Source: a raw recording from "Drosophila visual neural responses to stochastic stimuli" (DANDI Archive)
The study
The authors alter single cell types in the motion-detection circuit of living fruit flies, mainly through ion channel expression, and ask how input timing relates to the speed tuning of the direction-selective T4 (light edge) and T5 (dark edge) cells. T4 receives excitation from Mi1 and Tm3 and inhibition from Mi4 and CT1.

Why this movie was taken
It is one of many recordings comparing manipulated flies with controls, not chosen for its content and possibly uneventful. This female's label is T4T5_GC6f_Mi4_TNT: tetanus toxin blocks synaptic output of Mi4, and T4 and T5 carry GCaMP6f (brighter when calcium rises). Two-photon imaging of the optic lobe, 930 nm. Left: fluorescence, fixed contrast. Right: dF/F against each pixel's 25th percentile in this clip, from -41.0% (black) to +408.9% (white). The clip covers 0 to 59.69 s in 195 frames, each averaging 4 raw frames (first 780 of 12762), at a stated 13 Hz; the header also says 3 Hz, taken as an error. Smoothed by 1 px, enlarged 2x. Visual stimuli were used, but their timing and type are not stored. Stored frames appear already motion-corrected, which can leave black margins and jumps; stripes or uniform flicker are probably stray stimulus light. Scale not recorded; orientation may be rotated or mirrored.

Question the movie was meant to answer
How do calcium signals in T4 and T5 behave during visual stimulation when Mi4 output is blocked, and where and when, if at all, do they change?

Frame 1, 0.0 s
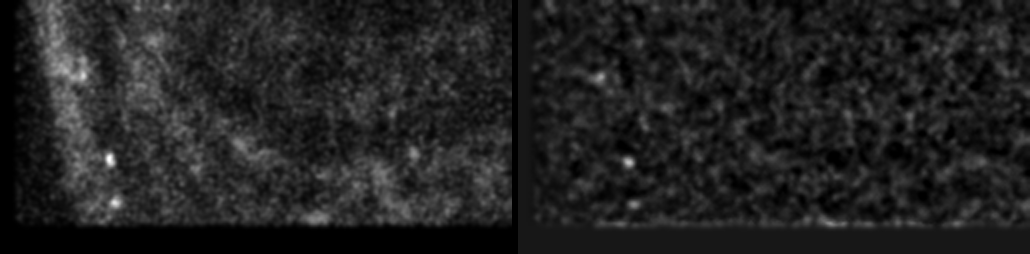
T4 and T5 are the fly's first direction-selective neurons, and each one compares light signals from neighbouring points in visual space. T4 dendrites in medulla layer 10 respond to moving light edges, T5 dendrites in the first lobula layer respond to dark edges, and both send axons to four lobula plate layers, one per preferred direction. In T4, Mi1 and Tm3 supply fast excitation, while GABA-releasing Mi4 and CT1 inhibit a displaced point on the dendrite. Other work suggests that this inhibition arrives late for preferred motion but overlaps excitation for null motion. Tetanus toxin cleaves synaptobrevin and so silences Mi4 output, which asks how much T4's timing and speed tuning depend on it. T5 lacks this direct Mi4 input and offers a partial internal comparison.

At the start, most of the T4/T5 neurites sit near resting calcium: GCaMP6f faintly fills a steep band and a more diffuse curved one, probably separate neuropil layers that I cannot name with confidence, and dF/F is mostly noise. A few compact spots beside the steep band exceed their own baseline, possibly active terminals or neurites. One frame cannot tell whether they are visually driven, spontaneous or shifted by movement.

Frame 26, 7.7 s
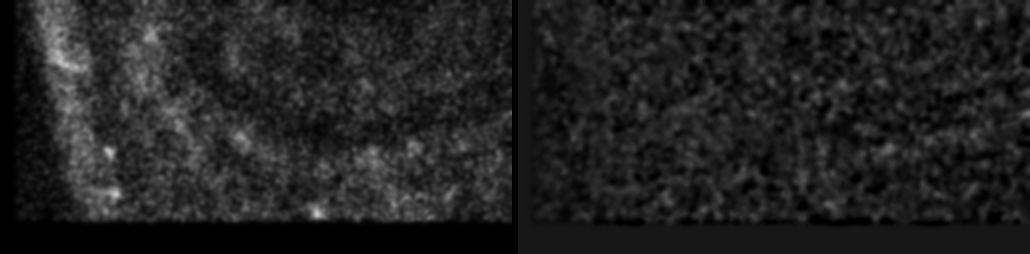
T4 and T5 stay close to resting calcium through these first 7.7 s: no neuropil layer or group of terminals brightens and decays together, and dF/F stays at noise level. The earlier suggestion that the compact spots were active terminals now looks weak. The spots persist in raw fluorescence while their dF/F excess fades, and that excess appeared at 0.0 and 2.5 s together with a bright tissue margin, which points to small shifts of the tissue. They are probably neurites or varicosities that hold much GCaMP6f or steadily high calcium.

The quiet suggests that losing Mi4 output does not by itself push these neurons into large, synchronous calcium signals. T4 would still need excitation from Mi1 and Tm3, and CT1 inhibition is left in place, so a lack of suitable moving edges is a plausible reason. Without stimulus times I cannot separate no stimulus from a weak response, and a steadily raised baseline would not show in dF/F.

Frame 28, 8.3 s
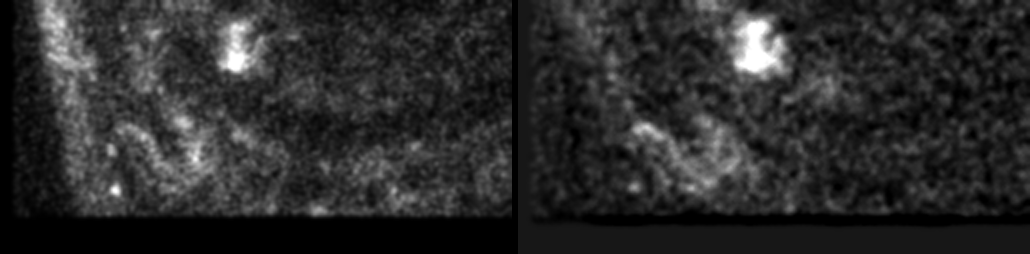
A small group of T4/T5 neurites has abruptly raised its calcium, the first clear response of the movie. A compact patch on the inner side of the curved band brightens moderately at 8.0 s and by 8.3 s reaches the top of the dF/F scale, about five times its baseline. A second group between the steep and curved bands rises more weakly over the same interval, including a thin, winding neurite. Most of the neuropil stays at rest, which argues against tissue shift or stray light.

Depolarisation probably opened voltage-gated calcium channels in a few neighbouring cells. Because these neurons map visual space, an edge crossing a small part of it would activate such a restricted group. The two sites could be different compartments of the same cells, or separate cells driven together; no connection is visible. GCaMP6f can rise faster than this, so calcium entry probably continued or recruited more neurites. Neither T4 identity nor an effect of Mi4 silencing can be read from this event.

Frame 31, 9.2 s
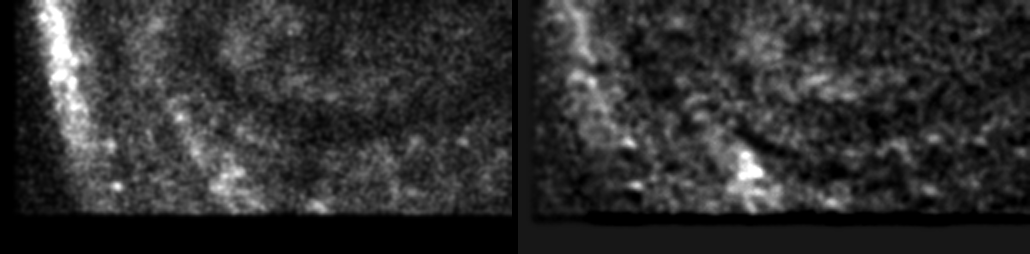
Calcium activity is now passing from one T4/T5 group to the next rather than staying in one spot. The inner patch stays saturated at 8.6 s, then falls to about a third of its peak by 9.2 s. A branched cluster between the bands peaks at 8.6 s and fades, and by 9.2 s neurites farther down the same strip take over. The steep band brightens at its upper end at 8.6 s, and the signal then extends downward along it. The tissue moves in these frames, carrying the compact spots beside this band by roughly one spot width, so some dF/F rims are probably movement. The activity travels several times farther, which movement cannot explain.

Since neighbouring columns view neighbouring points in space, a moving edge is the likeliest driver, recruiting new columns as calcium is cleared from earlier ones. The decay is roughly what GCaMP6f allows after input ends. Spontaneous spread remains possible. The earlier picture of a single restricted group was too narrow. Responses here stay local and brief with Mi4 silenced, but T4 and T5 cannot be separated and no control is shown.

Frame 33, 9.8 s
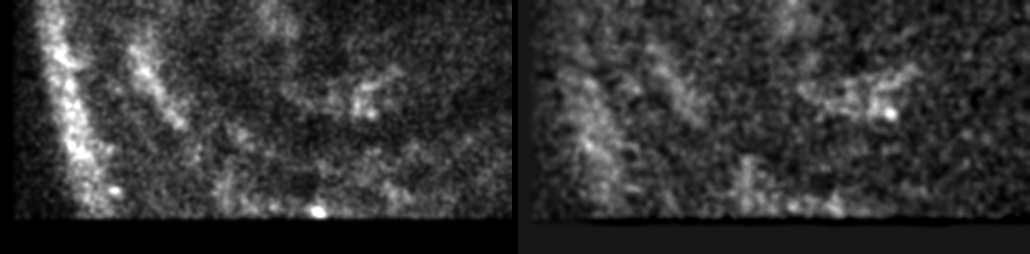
Calcium activity keeps travelling through the T4/T5 arbors, now along three strips of neuropil in parallel. In the strip between the bands, the cluster that was saturated at 9.2 s fades by 9.5 s and more by 9.8 s, while weaker signal remains farther down. The steep band's excess also moves toward its lower end. On the inner side of the curved band, branched neurites farther along rise at 9.5 s, and one compact varicosity brightens most by 9.8 s. Such parallel progress fits a moving edge crossing several retinotopic layers, although spontaneous activity is not excluded.

At 9.8 s, elongated neurites higher in the middle strip also switch on, behind the fading cluster. A single edge driving this strip in sequence is therefore too simple; a second edge, or cells with another preferred direction or polarity, is possible. Their bright fluorescence but modest dF/F suggests a higher baseline. The tissue moves only slightly, too little to relocate these arbors. Mi4's contribution remains unreadable.

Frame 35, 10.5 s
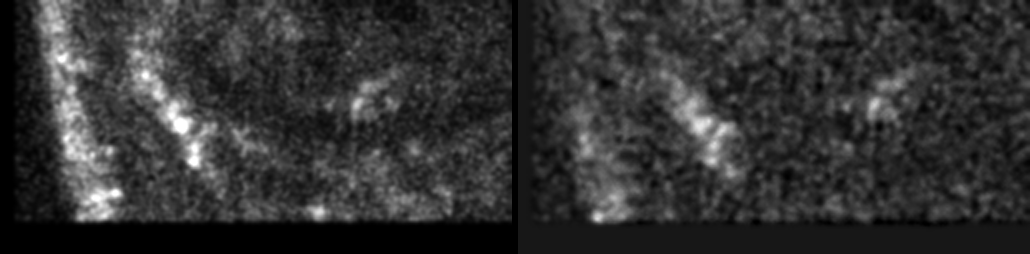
A second wave of calcium is now moving down the strip between the bands, in the same direction as the first. The elongated neurites that switched on at 9.8 s strengthen by 10.2 s, and the signal reaches farther down. By 10.5 s it resolves into a row of separate varicosities, with the upper part weaker. Their modest dF/F at 9.8 s therefore partly reflected an early phase of the rise, not only a high baseline.

Elsewhere the first wave is ending. The lower cluster in this strip has dropped to about a third of its peak by 10.2 s, the inner varicosity loses its peak while its branch stays weakly active, and the steep band's excess reaches its lowest end.

A faint uniform signal is also growing, even beyond the tissue, so it is probably stimulus light leaking into the detector: the display seems to be brightening as both waves pass. That favours T4, which prefers light edges while T5 prefers dark ones (PMC7069908). It makes the dark trailing edge of a bar a less likely cause of the repeat than a second light edge or other T4 subtypes. Whether timing is altered with Mi4 silenced needs controls.

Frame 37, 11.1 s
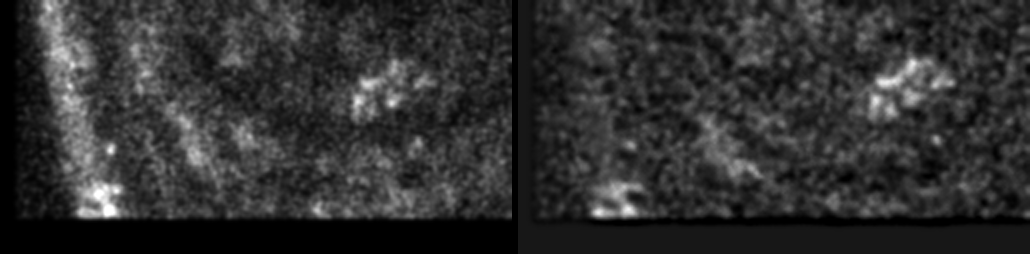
Calcium in the T4/T5 strip between the bands is draining away as the second wave reaches its lower part. By 10.8 s the upper neurites have dimmed and the lowest varicosity stands out, and by 11.1 s only faint signal remains, slightly farther down. This loss over about 0.6 s fits calcium clearance and GCaMP6f decay once excitation has passed.

On the inner side of the curved band, meanwhile, the branched neurites strengthen at 10.8 s and recruit more branches away from the middle strip by 11.1 s. Their weak activity at 10.5 s was therefore the start of a rise, not the tail of the first wave as I suggested. The steep band's lowest end also holds its signal and sharpens into compact spots, but the field edge hides any further spread.

The opposing changes argue against stray light. They are probably one stimulus reaching different retinotopic positions, though different preferred directions or polarities could also explain them. Mi4's contribution remains unreadable.

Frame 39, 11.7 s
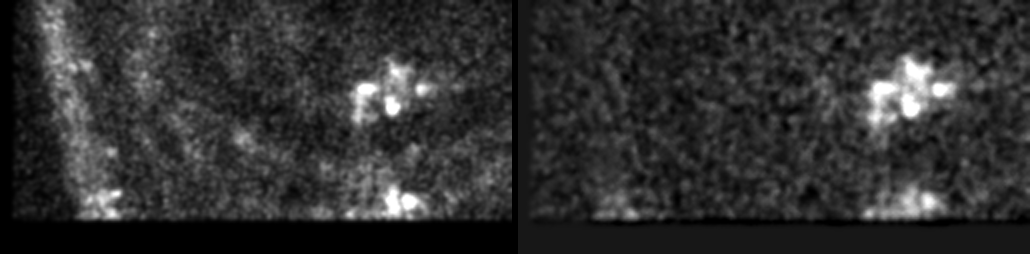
The T4/T5 neurites on the inner side of the curved band now reach their strongest calcium signal since this branch began to rise, while the other active strips fall silent. One varicosity saturates the dF/F scale by 11.4 s. By 11.7 s the central and farthest varicosities have brightened too, while the small ones nearest the curved band dim. This build-up over about a second is slower than GCaMP6f's rise, so excitation probably continued and recruited neighbouring terminals in turn, as a slowly moving edge could do.

A separate group across the curved band, at the field edge, switches on by 11.4 s and stays active at 11.7 s. It may be another layer seeing the same stimulus, or cells with a different preference. Meanwhile the middle strip is back near baseline and the steep band's lowest end is fading, so the drive is not global. Strong responses clearly occur with Mi4 silenced, but saturation hides their peak size. The stray display light is still rising, which keeps T4 the likelier source, although the label itself cannot separate T4 from T5.

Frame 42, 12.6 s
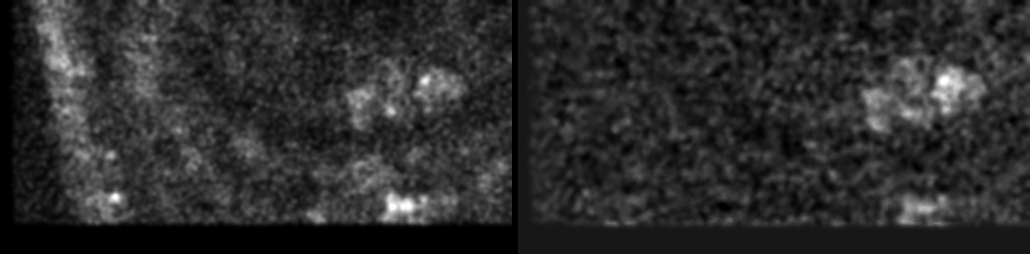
Excitation of the T4/T5 neurites on the inner side of the curved band is now ending, except at their far end. The three neighbouring groups stay strongly active through 12.0 s, and by 12.3 s the farthest one recruits varicosities beyond it. The near and central groups then fall sharply together by 12.6 s, while the farthest holds the strongest signal. The near groups therefore stayed active longer than my "in turn" suggested: recruitment is staggered, but activity overlaps widely.

The group across the curved band follows a similar course, strongest around 12.0 to 12.3 s, weakly recruiting a farther neighbour, then dropping. Matching timing probably reflects one moving edge reaching corresponding positions in two layers; a faint process between them hints at shared axons, but I cannot trace it. The steep band's remaining bright spot has little dF/F, so it is mostly baseline fluorescence. Mi4's effect on these durations needs controls.

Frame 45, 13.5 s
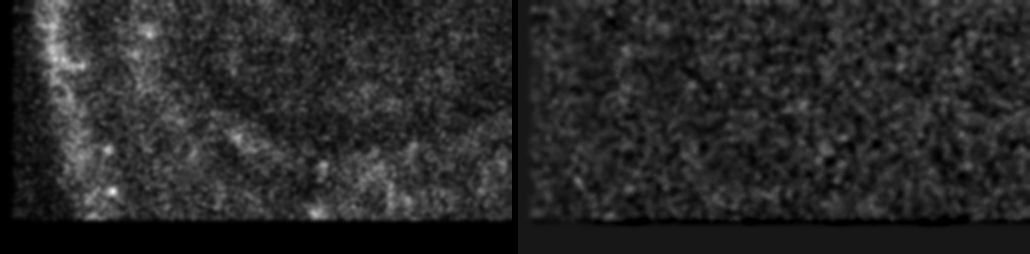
The T4/T5 response has ended, and calcium is back near rest in every layer in view. The farthest group on the inner side of the curved band, still the strongest at 12.6 s, is only faint by 12.9 s, as are its near neighbours and the group across the band. By 13.2 s all are close to the noise, and nothing new switches on by 13.5 s. The compact spots beside the steep band stay bright without dF/F, so tissue drift or focus loss is an unlikely cause, and their high baseline reading holds.

So quick a fall suggests that input had probably stopped by about 12.6 s, leaving calcium extrusion and GCaMP6f unbinding. The uniform stray light, which had climbed since about 8 to 9 s, levels off at the same time. The display had therefore probably finished brightening, so the light edge had run its course. A small uniform dF/F offset remains, and it is light rather than calcium. The episode lasted roughly 5 s. With Mi4 silenced, these cells show no visible prolonged afterdischarge, but subtler timing effects need controls.

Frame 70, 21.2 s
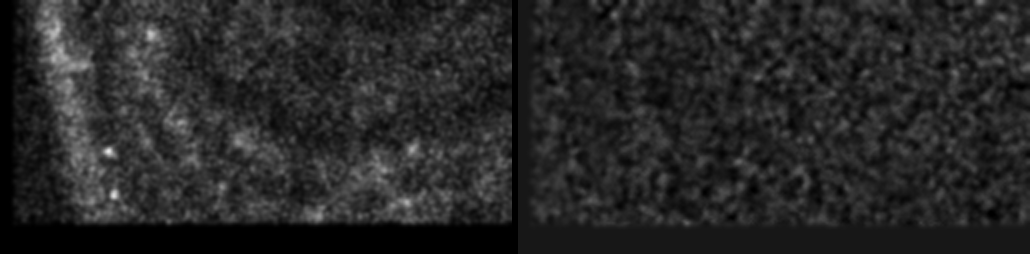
T4 and T5 stay at resting calcium for nearly 8 s after the response, with no rebound, delayed afterdischarge or second episode. Both bands keep their faint fluorescence, and no branch or varicosity that was active earlier rises above dF/F noise. The compact spots beside the steep band remain bright without a sustained dF/F change, again pointing to a high baseline. The bright tissue margin at 16.0 and 20.0 s is motion correction at the field edge, and the pinpoints at 20.0 s are too small and brief to count as activity.

The uniform stray light meanwhile stays high until about 20 s, equally inside and outside the tissue. The display therefore probably remains bright, and the cells ignore this steady light, as motion detectors should. That ties the earlier 5 s episode to the change in the scene rather than to spontaneous firing. With Mi4 silenced, the remaining inhibition and a lack of moving edges are apparently enough to keep these cells quiet. The added light lifts dF/F slightly everywhere, so a subthreshold depolarisation or a small steady calcium rise would escape this measurement.

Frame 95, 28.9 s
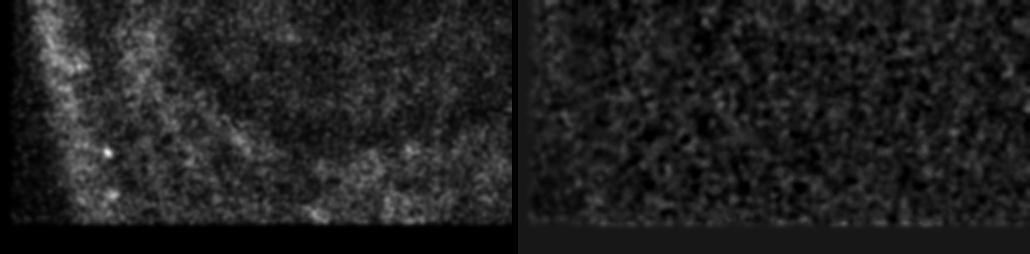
T4 and T5 remain at resting calcium although the scene probably darkens in this interval. The uniform stray light falls from about 21 s to its initial level near 25.5 s, and no layer, branch or varicosity rises above dF/F noise meanwhile, including the strips that carried the earlier waves. The silence has now lasted over 15 s.

T5 prefers dark edges and T4 light ones (PMC7069908). The arbors active during brightening are therefore probably T4, the cells directly deprived of Mi4, while T5 here is not visibly driven. A control fly of the same study shows the same light course and does respond to darkening, in a separate band. So does another fly with silenced Mi4, which argues against a general loss of dark responses. The imaged plane or the edge direction could explain the difference.

The compact spots beside the steep band dim separately, the upper at 25.2 s and the lower at 28.9 s, without matching neurites. Small focus changes probably explain this, since the field edge also shifts around 27.7 s.

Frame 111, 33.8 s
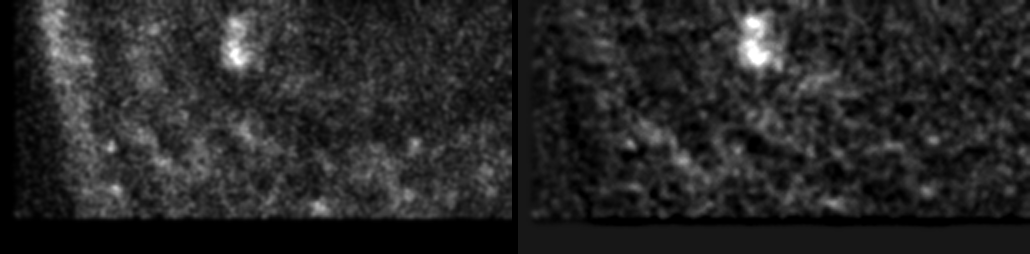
A second calcium response has begun after about 20 s of rest. T4 and T5 stay quiet through 33.2 s, an inner patch rises at 33.5 s, and by 33.8 s this compact, two-lobed patch on the inner side of the curved band saturates the dF/F scale. A thin neurite in the strip between the bands rises more weakly. This resembles the opening at 8.0 to 8.3 s, a strong inner patch with a weaker winding neurite between the bands, so a repeated stimulus about 25 s later becomes likelier, although two events do not exclude spontaneous activity.

The tissue also shifts at 33.8 s, with a changed margin and altered fluorescence in the curved band. The faint, scattered dF/F elsewhere may therefore be partly movement, but the patch is too strong and confined for that.

The neurons have thus recovered enough to respond strongly again with Mi4 output blocked. The same patch responds, but whether activity will travel as before remains open.

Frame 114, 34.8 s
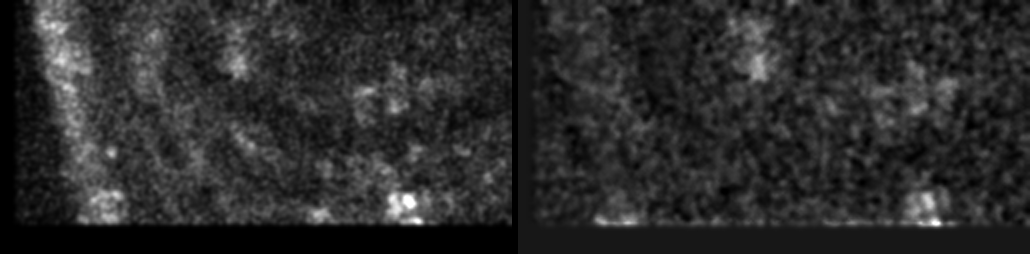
The strong T4/T5 patch on the inner side of the curved band is losing its calcium, while weaker activity appears farther along that side. Both lobes stay at or near the top of the dF/F scale through 34.5 s, then fall sharply by 34.8 s, so excitation probably lasted several hundred milliseconds before clearance took over. A faint, diffuse rise beside the patch at 34.2 s extends away by 34.5 s and resolves into separate clusters by 34.8 s, as expected if a moving edge recruits new columns. These clusters follow the patch within about a second, much sooner than the roughly 3 s of the first episode.

The winding neurite in the middle strip peaks weakly around 34.2 s and fades, without the saturated cluster that followed in the first episode. The steep band brightens only weakly at 34.5 s. The similarity to that opening is therefore only partial; the stimulus direction or speed may differ.

The group across the curved band and the steep band's lowest end also brighten at 34.8 s. The tissue is nearly still between these frames, so calcium entry is the likely cause. Mi4's contribution still needs controls.

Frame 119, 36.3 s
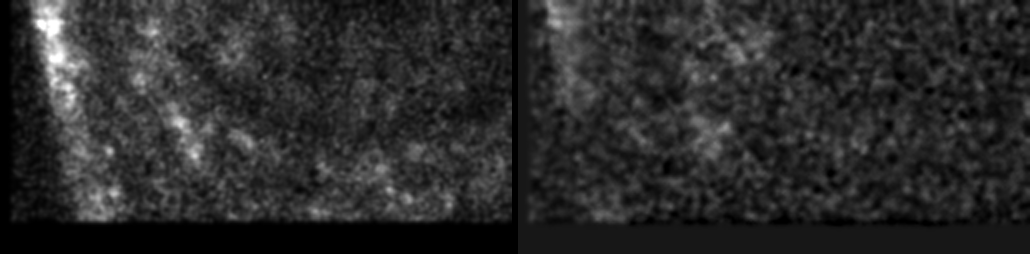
Activity is switching from one set of T4/T5 arbors to another. The group across the curved band peaks at 35.1 s, engages a neighbour, then collapses by 35.7 s and is silent by 36.0 s. The clusters on the inner side fade on a similar schedule, again suggesting that corresponding positions share a drive.

As they fall silent, neurites in the lower half of the middle strip light up at 36.0 s, and the signal reaches higher by 36.3 s. The steep band's lowest end peaks around 35.4 to 35.7 s, before its upper end at 36.3 s. In the first episode both strips were active early and calcium ran the other way, from the upper end down. The stray light is rising again, so the scene is probably brightening as before. A light edge moving in another direction explains the changed order better than a change of polarity.

The inner patch dips at 35.1 s and recovers by 35.7 s to about half its peak. A sideways tissue shift may deepen the dip but is too small to produce this second rise. Mi4 silencing leaves successive local responses intact, but its effect on their timing needs controls.

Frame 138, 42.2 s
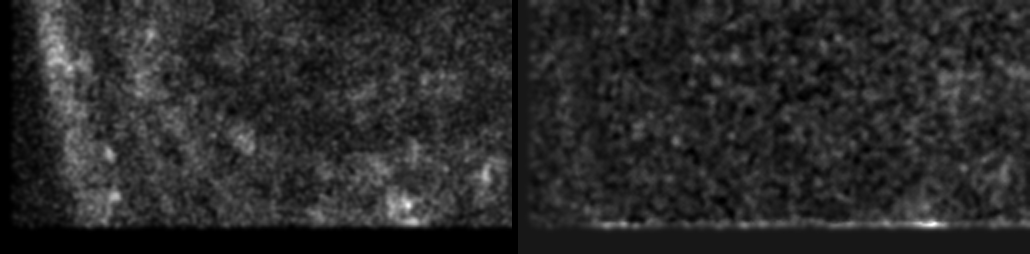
The second T4/T5 episode ends with calcium climbing the middle strip and thin neurites lighting up between the strips. By 36.6 to 37.2 s the excess in this strip has moved to its upper part, opposite to both waves of the first episode. From 36.9 to 37.5 s two slender processes form a sharp V, one running toward the steep band and the other crossing the curved band to its inner side. Such fibres are probably axons or branches linking the strips, so "different compartments of the same cells" is now more plausible, though two overlapping neurites could look alike.

By 38.2 s these arbors are silent, shortly after the stray light has levelled off. Again the response ends with the brightening, here after roughly 4.5 s, without visible afterdischarge while Mi4 is silenced.

A small, separate calcium rise begins at 41.8 s and peaks by 42.2 s, at the curved band's lower end, on its far side and in the farthest inner group. The tissue is still in these frames and the light steady, so brief spontaneous input, or a stimulus feature that the stray light does not report, may have driven it.

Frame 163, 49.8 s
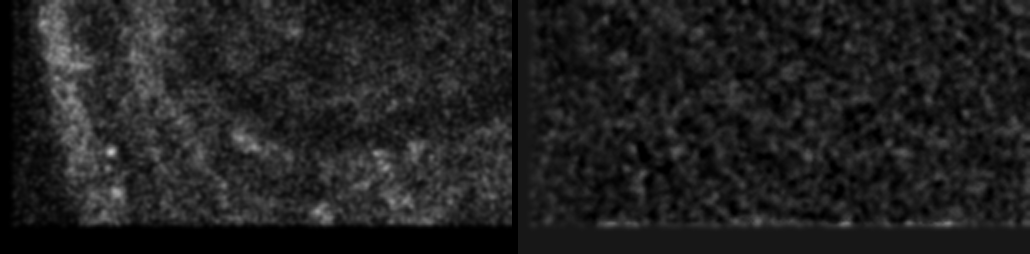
The small calcium event of 41.8 to 42.2 s ends quickly, and T4 and T5 then stay at rest through 49.8 s. The groups at the lower end and far side of the curved band dim between 42.5 and 42.8 s, within about a second of starting, and no wave follows. The tissue shifts only as they fade, so movement did not create them.

The uniform stray light falls from about 45 s and is nearly back to its low level by 49.8 s, so the scene probably darkens again. As in the first darkening, no strip or branch rises above noise. Two darkenings without a response and two brightenings with one make these arbors look selective for light edges, as expected of T4 (PMC7069908). A control fly with the same light course shows bands that respond to the darkening, so the stimulus itself can drive such cells; they may lie outside this plane or prefer other directions.

Apart from the brief event, the cells have now rested for more than 11 s, without self-sustained activity while Mi4 is silenced. The two episodes began about 25 s apart, so a regular stimulus would return near 59 s.

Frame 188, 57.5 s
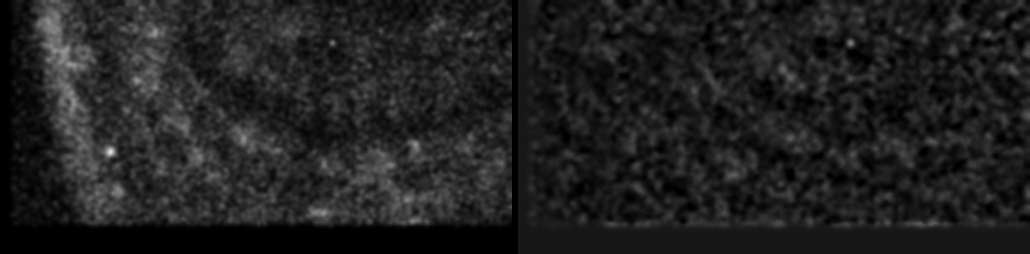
T4 and T5 stay at resting calcium through 57.5 s, so the rest since the second episode has lasted about 19 s, apart from the small event at 42 s. No strip, branch or varicosity rises above dF/F noise. The slightly patchier texture on the inner side of the curved band at 57.5 s is too weak and diffuse to call a response, and altered fluorescence at the field edge suggests a small tissue shift.

The two compact spots beside the steep band vary independently: the upper one is dim at 51.1 s while the lower is bright, and the upper has recovered by 53.5 s. Neighbouring neurites do not follow, which again fits tiny structures moving in and out of focus better than calcium signalling.

The stray light is low and steady here, so the display is probably dark and still. This pause nearly matches the roughly 20 s gap between episodes, as expected if discrete stimuli, not self-generated bursts, drive these cells while Mi4 is silenced. A response near 59 s would strengthen that idea.

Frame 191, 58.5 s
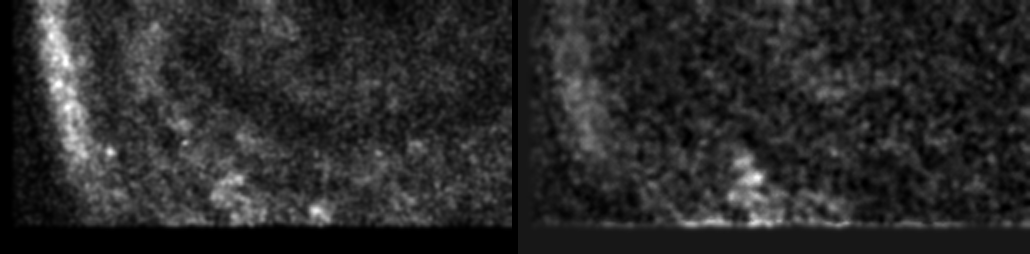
A third calcium response has begun in T4 and T5, about 24 to 25 s after the second. A branched group in the strip between the bands lights up by 57.8 s. Calcium then passes to neighbouring neurites farther down by 58.2 s, while the first branches fade, and by 58.5 s to the lowest ones in view. The steep band brightens at its upper end by 58.2 s, and the excess extends downward by 58.5 s. The tissue shifts slightly at 57.8 s and largely returns by 58.5 s, which can alter the margin but cannot carry signal this far along two strips.

The stray light begins to rise again from about 58 s, so the scene is probably brightening for the third time, and each brightening has brought a response. That strongly favours a repeated visual stimulus over spontaneous bursts. The downward progress in both strips resembles the first episode more than the second, so the same motion may have returned. The inner patch is weaker this time, however, and fades quickly. With Mi4 silenced, neighbouring columns still appear to be recruited in sequence, but their timing needs controls.

